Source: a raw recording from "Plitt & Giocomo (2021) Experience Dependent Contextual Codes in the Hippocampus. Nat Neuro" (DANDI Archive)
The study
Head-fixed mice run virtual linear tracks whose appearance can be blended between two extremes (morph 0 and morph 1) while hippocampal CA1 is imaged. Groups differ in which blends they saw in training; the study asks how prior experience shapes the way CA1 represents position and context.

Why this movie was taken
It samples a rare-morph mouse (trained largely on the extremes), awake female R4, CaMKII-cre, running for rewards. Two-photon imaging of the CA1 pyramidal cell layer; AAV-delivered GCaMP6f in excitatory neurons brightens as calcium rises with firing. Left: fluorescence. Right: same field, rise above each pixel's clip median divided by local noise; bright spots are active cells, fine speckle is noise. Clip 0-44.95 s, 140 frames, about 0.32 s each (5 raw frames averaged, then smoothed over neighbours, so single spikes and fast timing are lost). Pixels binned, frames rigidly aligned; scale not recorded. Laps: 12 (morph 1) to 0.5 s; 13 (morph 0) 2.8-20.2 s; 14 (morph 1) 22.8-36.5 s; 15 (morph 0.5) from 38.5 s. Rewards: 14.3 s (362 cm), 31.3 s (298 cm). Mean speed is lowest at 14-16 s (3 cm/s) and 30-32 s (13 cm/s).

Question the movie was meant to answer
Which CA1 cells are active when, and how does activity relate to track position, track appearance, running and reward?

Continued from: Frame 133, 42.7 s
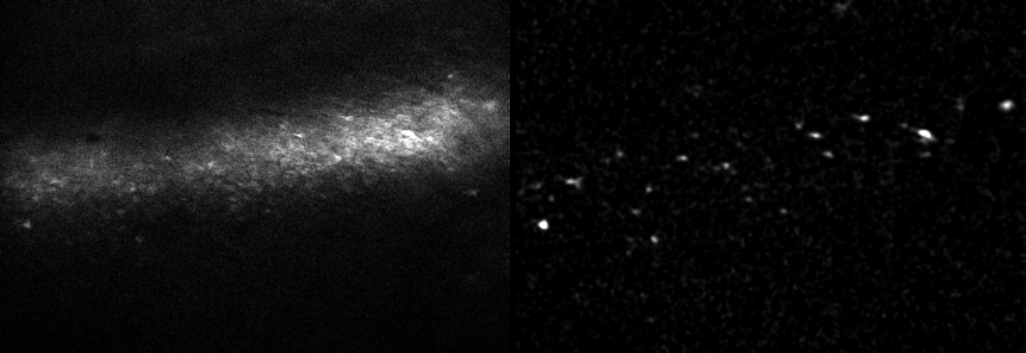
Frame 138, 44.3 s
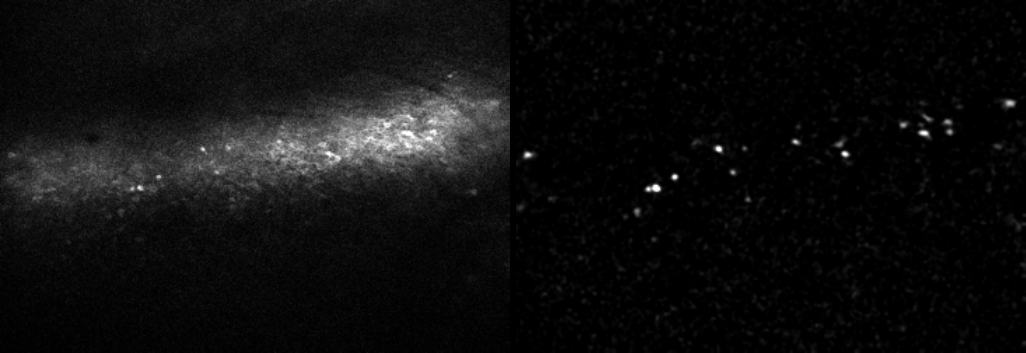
CA1 hands lap 15 activity through another relay of pyramidal neurons, clearest at the sparse end, with morph 0.5 still on and no reward yet, although the mouse has slowed and licks briefly at 43.0-43.5 s. The bright sparse-end soma holds to 43.0 s and is nearly gone by 43.7 s, a fall compatible with GCaMP6f decay after firing stops; the branched signal fades too. Meanwhile a soma nearer mid-layer, faint at 42.7 s, is bright from 43.0 s. Its touching neighbour emerges at 43.7 s, matches it at 44.0 s and exceeds it by 44.3 s. Both are visible together, so this is a handover between cells, and two more somata toward mid-layer switch on in turn by 44.3 s. That local order could be chance, since earlier successions were scattered.

At the dense end, the persistent central soma weakens as several neighbours join from 44.0 s. The far-end signal dims, then levels off with only a slight rise at 44.0 s, so any renewed firing is weak. A mid-layer cell and a dense-end cell active now also fired at about 220 and 250 cm in lap 14. They come about a second sooner after the lap start in this faster run but within about 15 cm of the same places, which favours position over elapsed time. Expectation of reward could also shape the new set.

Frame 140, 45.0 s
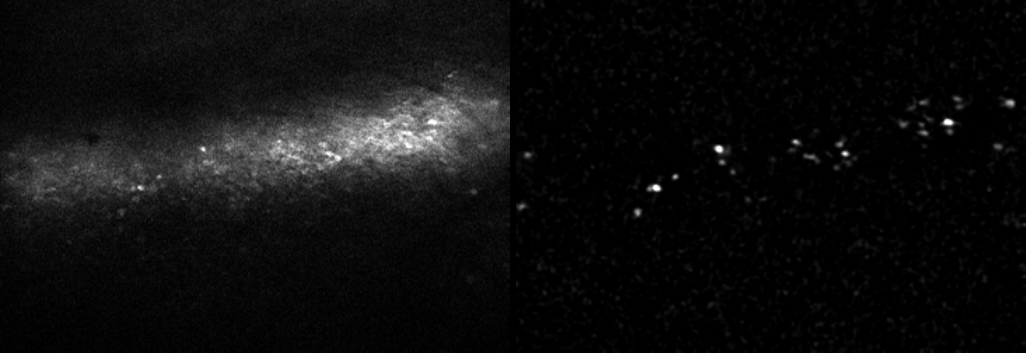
CA1 completes one local handover and begins another as the mouse continues lap 15, morph 0.5. In the touching sparse-end pair, the earlier soma drops out by 44.6 s while its successor stays bright. Of the two somata nearer mid-layer, the first is already fading as the second strengthens, so the local succession continues. The soma at the far sparse end weakens too.

At the dense end, a modest signal at 44.3 s becomes the strongest cell there by 44.6 s, probably from a burst of spikes, while its close partner stays weak and the brightest nearby soma dims. Neighbours moving in opposite directions fit offset place fields better than a shared running signal. The set barely changes from 44.6 to 45.0 s, but smoothing at the clip's end could exaggerate that stability.

Across the clip, turnover at fixed morph argues against a pure appearance code. At matched positions the blended lap resembles the morph 1 lap, most clearly over the first 100 cm and more weakly toward 250 cm, while the morph 0 lap resembles neither beyond the first 50 cm or so. That is the pattern expected if CA1 treats this blend as the familiar morph 1 track, but one lap of each cannot make it a rule.

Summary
CA1 represents the run through a sparse, changing set of pyramidal neurons. GCaMP6f brightens as each one fires and fades over hundreds of milliseconds, so most cells stay near baseline while a few to a few dozen stand out. During lap 13 (morph 0, 2.8-20.2 s), scattered somata rose and fell in staggered fashion, many for only a second or two. Activity was widespread at 13.9 s and thinned by 14.9 s as the mouse slowed after reward, yet some dense-end cells stayed active for seconds. Lap 14 (morph 1, 22.8-36.5 s) used a largely different set. Several cells rose before the 31.3 s reward, two dense-end somata outlasted it, and the layer did not empty with the milder slowing. Lap 15 (morph 0.5, from 38.5 s) brought back many lap 14 cells in similar order, with new members added. Cells were also recruited between laps. Inputs from CA3 and entorhinal cortex, shaped by inhibition, probably drive these sequences, but none was imaged.

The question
The movie answers partly. Staggered turnover within each fixed morph (5.8-12.0, 24.3-28.5 and 39.1-45.0 s) argues against a pure appearance code and fits place fields. Cells returning in lap 15 mostly fired within about 15 cm of their lap 14 position, many of them 0.3-1 s sooner in the faster lap. This leans toward position, although the population as a whole fits elapsed time nearly as well. Appearance matters too: at matched positions, population activity in the blended lap correlates with morph 1 (about 0.4, above any shuffle) but barely with morph 0 (0.1), and morph 0 with morph 1 hardly at all (0.03). CA1 thus seems to treat this blend as morph 1. No second morph 0 lap shows how repeatable that map is, and in a clip from another mouse even same-track laps matched poorly, so remapping is likely but unproven. Running matters at most in part. Cells bright around the two rewards were different sets, and one mid-layer cell fired at roughly 310-355 cm both before the lap 13 reward and after the lap 14 reward, following place and not reward. Other reward-period cells could still code reward, slowing or licking.

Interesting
First, the gaps between laps recruit their own cells, and the set depends on the gap. The cells of 0.6-3.6 s returned in order at 36.5-38.8 s, both after morph 1, but mostly stayed weak or silent at 20.4-22.6 s, after morph 0. They may carry a memory of the lap just run, as retrospective splitter cells do elsewhere [PMC9829411]. I am confident that the cells return, but three gaps cannot fix the cause; the cue could also be running or what the screen shows. Many gaps after each morph, with speed matched, would test it.

Second, touching somata hand over activity (37.5-38.2 and 43.7-44.6 s). Local inhibition could separate their firing, or their fields could be neighbours by chance. Imaging in freely moving mice found no relation between firing position and anatomical position among CA1 place cells [PMC12933062], which favours chance. I am fairly sure of the handovers and unsure of any local rule. Comparing field offsets with shuffled cell positions, then silencing interneurons, would test it.

Third, elongated signals at the dense end look like processes, some joined to somata. One returned with the same place and shape at 25.2-26.5 and 40.8-41.4 s, near the same stretch of track, so motion or focus is an unlikely cause. They could report dendritic calcium from back-propagating or local spikes, or obliquely cut somata. I am moderately confident. Sparse labelling and faster volumetric imaging would separate dendritic from somatic events.

